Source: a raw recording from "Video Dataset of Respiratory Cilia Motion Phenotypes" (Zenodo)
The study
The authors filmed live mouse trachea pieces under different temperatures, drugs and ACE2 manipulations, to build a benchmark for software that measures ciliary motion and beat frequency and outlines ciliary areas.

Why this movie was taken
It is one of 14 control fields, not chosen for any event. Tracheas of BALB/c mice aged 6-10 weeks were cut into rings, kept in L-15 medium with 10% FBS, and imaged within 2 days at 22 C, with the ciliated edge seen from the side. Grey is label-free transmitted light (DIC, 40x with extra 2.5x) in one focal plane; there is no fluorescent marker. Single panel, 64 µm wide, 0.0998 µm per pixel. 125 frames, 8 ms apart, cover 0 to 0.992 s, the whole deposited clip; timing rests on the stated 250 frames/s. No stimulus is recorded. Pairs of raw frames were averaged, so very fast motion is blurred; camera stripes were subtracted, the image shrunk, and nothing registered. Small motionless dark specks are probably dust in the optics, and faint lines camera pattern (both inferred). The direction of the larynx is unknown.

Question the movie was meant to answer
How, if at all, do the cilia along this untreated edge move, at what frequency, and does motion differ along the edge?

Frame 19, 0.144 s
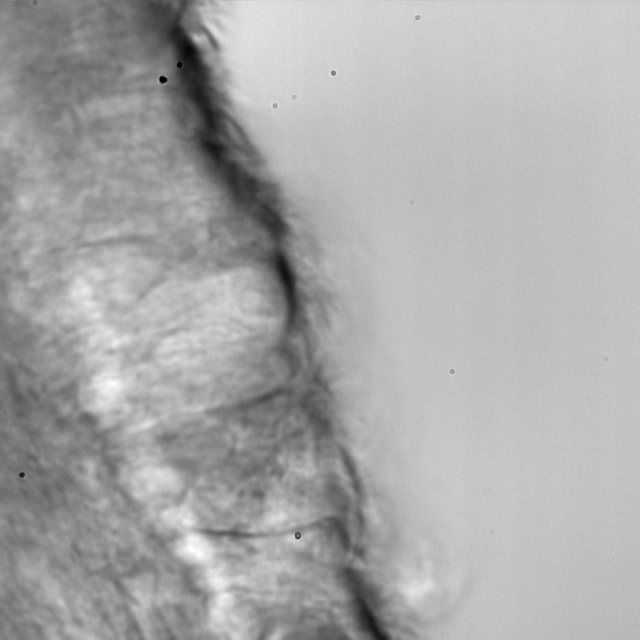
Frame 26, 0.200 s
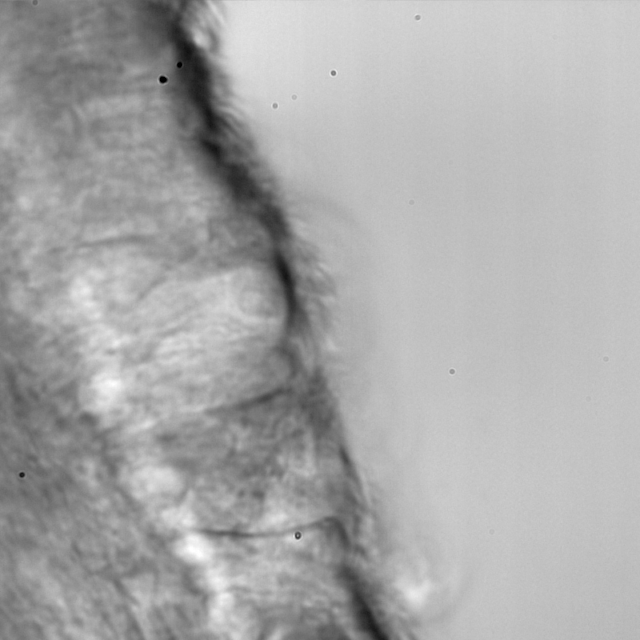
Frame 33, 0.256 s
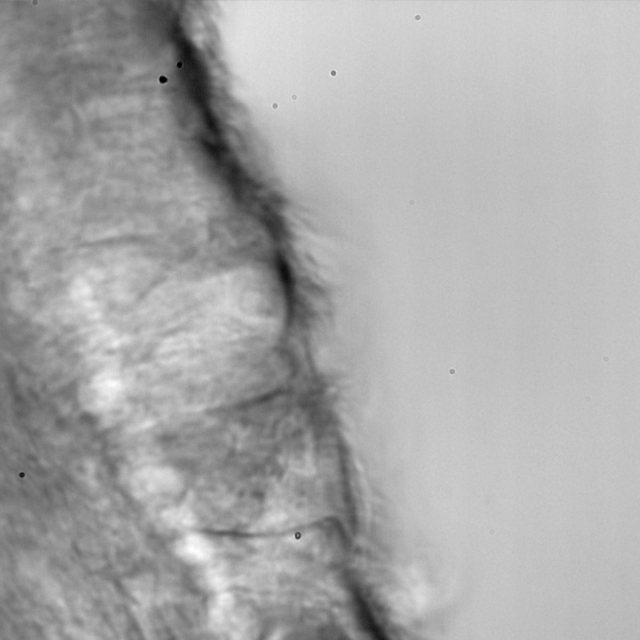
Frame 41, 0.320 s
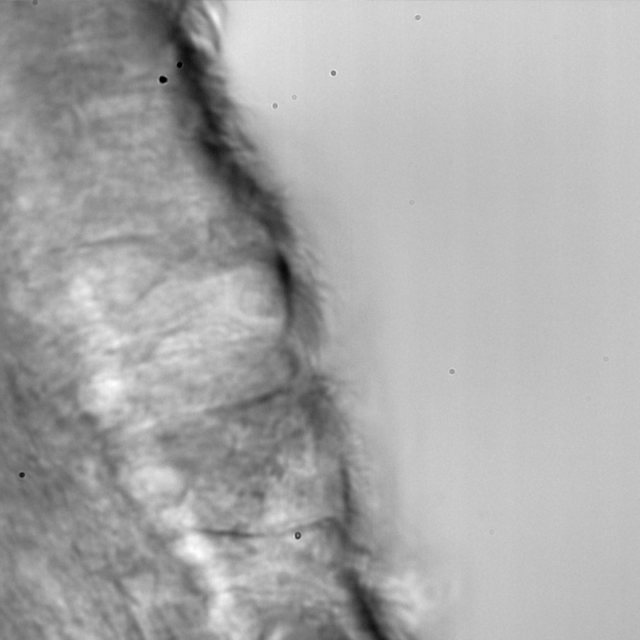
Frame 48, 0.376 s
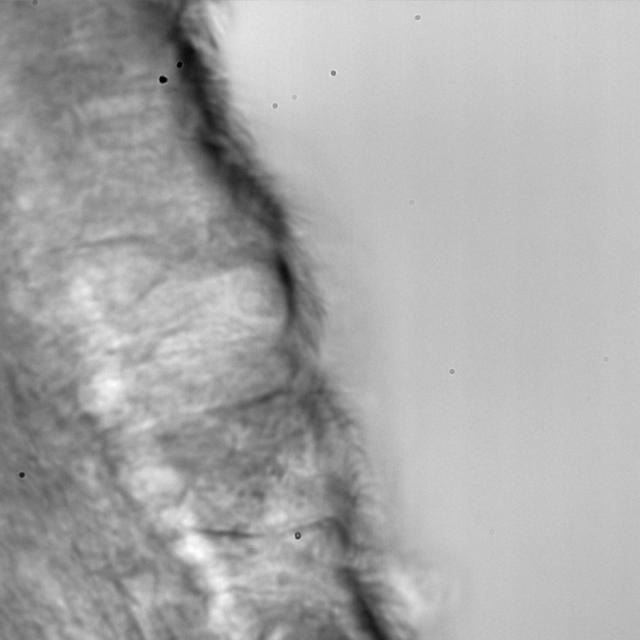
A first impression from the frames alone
Far upper cilia may shorten their interval from about 0.2 s to about 0.1 s halfway through the clip. Flat or low postures noted here fall near 0.15, 0.35 and 0.58 s, then near 0.68, 0.77, 0.88 and 0.97 s. The intervals go from about 0.2 s to about 0.1 s. The summary calls this stretch 5 Hz and only 'less regular later', but the listed times fit a spontaneous change to about 10 Hz, which is close to the ordinary rate for this tissue. The alternative is a 10 Hz beat throughout, with every second fold weak or missed early: outward postures near 0.40 and 0.48 s leave room for an unseen fold between them. Either reading undermines the 5 Hz figure and the claim that the whole edge is slow. The postures are from the frames; the doubling is inference.

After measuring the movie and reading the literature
Upper cilia: a mixed rhythm, doubling not shown
In a one-second film of mouse windpipe, one stretch of cilia gains some fast movement late on, but in none of four measured windows does the fast repeat overtake the slow one, so a true doubling of the beat is not shown, though the film is too short to rule it out.

The first reader saw flat postures of the far upper cilia about 0.2 s apart early and 0.1 s apart late, and suggested that the beat doubled. The decisive tests, a longer clip, another focal depth and tracking of single cilia, cannot be run on this 1 s, single-plane film. With what is here, the closer late events are seen, but a doubling is not shown and not excluded.

The image is steady. At u 130-145 low postures fall at 0.10, 0.18, 0.36 and 0.58 s, then at 0.77, 0.88 and 0.95 s. I divided the stretch into four windows. In 4 of 4 the late fast repeat (-0.14 to 0.09) stays below the slow one (0.24 to 0.38), whereas in a constructed switch the two become level, 0.25 and 0.27.

Several results point the other way. The fast repeat and the fast power rise in 4 of 4 windows, power by 1.6-2.2 fold. The balance of 10 to 5 Hz power shifts by 2 log2 units, and at u 145-175 it changes sign. One of five windows has p 0.023, uncorrected. Yet signals with the same spectrum and no change reach the power rise by chance in 4 of 4 windows (p 0.18-0.47), and the test has only modest power: a full artificial switch gives p 0.04. Survival of the 200 ms repeat is no evidence against doubling, because the artificial switch keeps it too.

The best reading is a mixed rhythm with a shifting balance. Fast power is already 2.5-4 times that of the lower patch early, and neighbouring parts of the upper edge show slow repeats near 200 or 264 ms with sub-peaks at 88 or 128 ms. Why they mix is untested: harmonics of one cycle, several bundles crossing a point, or overlapping depths. The reader is right that one 5 Hz figure does not describe the upper edge.

Half-period gains of this kind also occur in 3 of 27 active tiles of the other controls, in 2 of 3 movies, none significant. The dataset record does not mention the effect. Patches of unequal frequency and unstable order are known from zebrafish (PMC9940908), and 12.6 Hz is usual for mouse trachea at 22-24 C (PMC4199259). What is left is a caution: over one second, a mixture can look like a change of pace.

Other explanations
1. True doubling in the same cilia, about 0.15. For: event spacing, balance shift of 2 log2 units, rises in 4 of 4 windows, u 145-160 p 0.023. Against: late fast repeat only -0.14 to 0.09; stationary surrogates reach the power change in 4 of 4 windows.
2. The 11 Hz neighbour extending into u 130-160 late, about 0.15. For: late dark streaks near 0.69, 0.78, 0.88 and 0.96 s span u 130-180. Against: coherence with it falls, 0.87-0.92 to 0.70-0.77.
3. Only even 0.2 s folds, below 0.03: late extra events are measured.
4. Artefact of recording, below 0.02: steady image, and the lower patch does not change (R -2.37, -2.49; slow repeat 0.40, 0.38). Pair averaging damps 11 Hz by about 1% and equally all through, so it cannot create the change (inference). A single focal plane can mix depths, and the 1 s excerpt can make a stationary mixture look like a change; both are live causes within the best explanation.

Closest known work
Nearest: PMC9940908 (opened, passages): zebrafish nose cilia beat in patches of different frequency, stable over 10 min, with kymograph order that is not stable over time. Same: patchwork and unstable order. Differs: zebrafish, no early-late test of a 2:1 change. Left as new: only the description of this mouse field.
PMC8827335 (opened, passages): disordered wave field in excised tracheas of other species; area-averaged frequency.
PMC4199259 (opened, passages): mouse trachea 12.6 +/- 2.3 Hz at 22-24 C; the fast part here is near that, the slow part below it.
PMC10394421 (opened, passages): takes the highest spectral peak per pixel.
PMC12566158, PMC3607980, PMC3555703 (opened, passages): methods and normal values; no doubling in the passages read.

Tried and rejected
Flow: 11.2-11.5 Hz at u 160-220; texture orientation too noisy to count beats. Wavelets: patchy, intensity and flow disagree. Three-harmonic combs (3.7-3.8 Hz explains 0.50 at u 165-225; 4.5 Hz explains 0.32 at u 100-145) fit better by construction, so are not proof. Argument from survival of the 200 ms repeat: rejected by my own control. Earlier statement that no control tile resembles doubling: withdrawn. Could not be run: a clip longer than 1 s, the 250 frames/s original, another focal depth, tracking of single cilia.

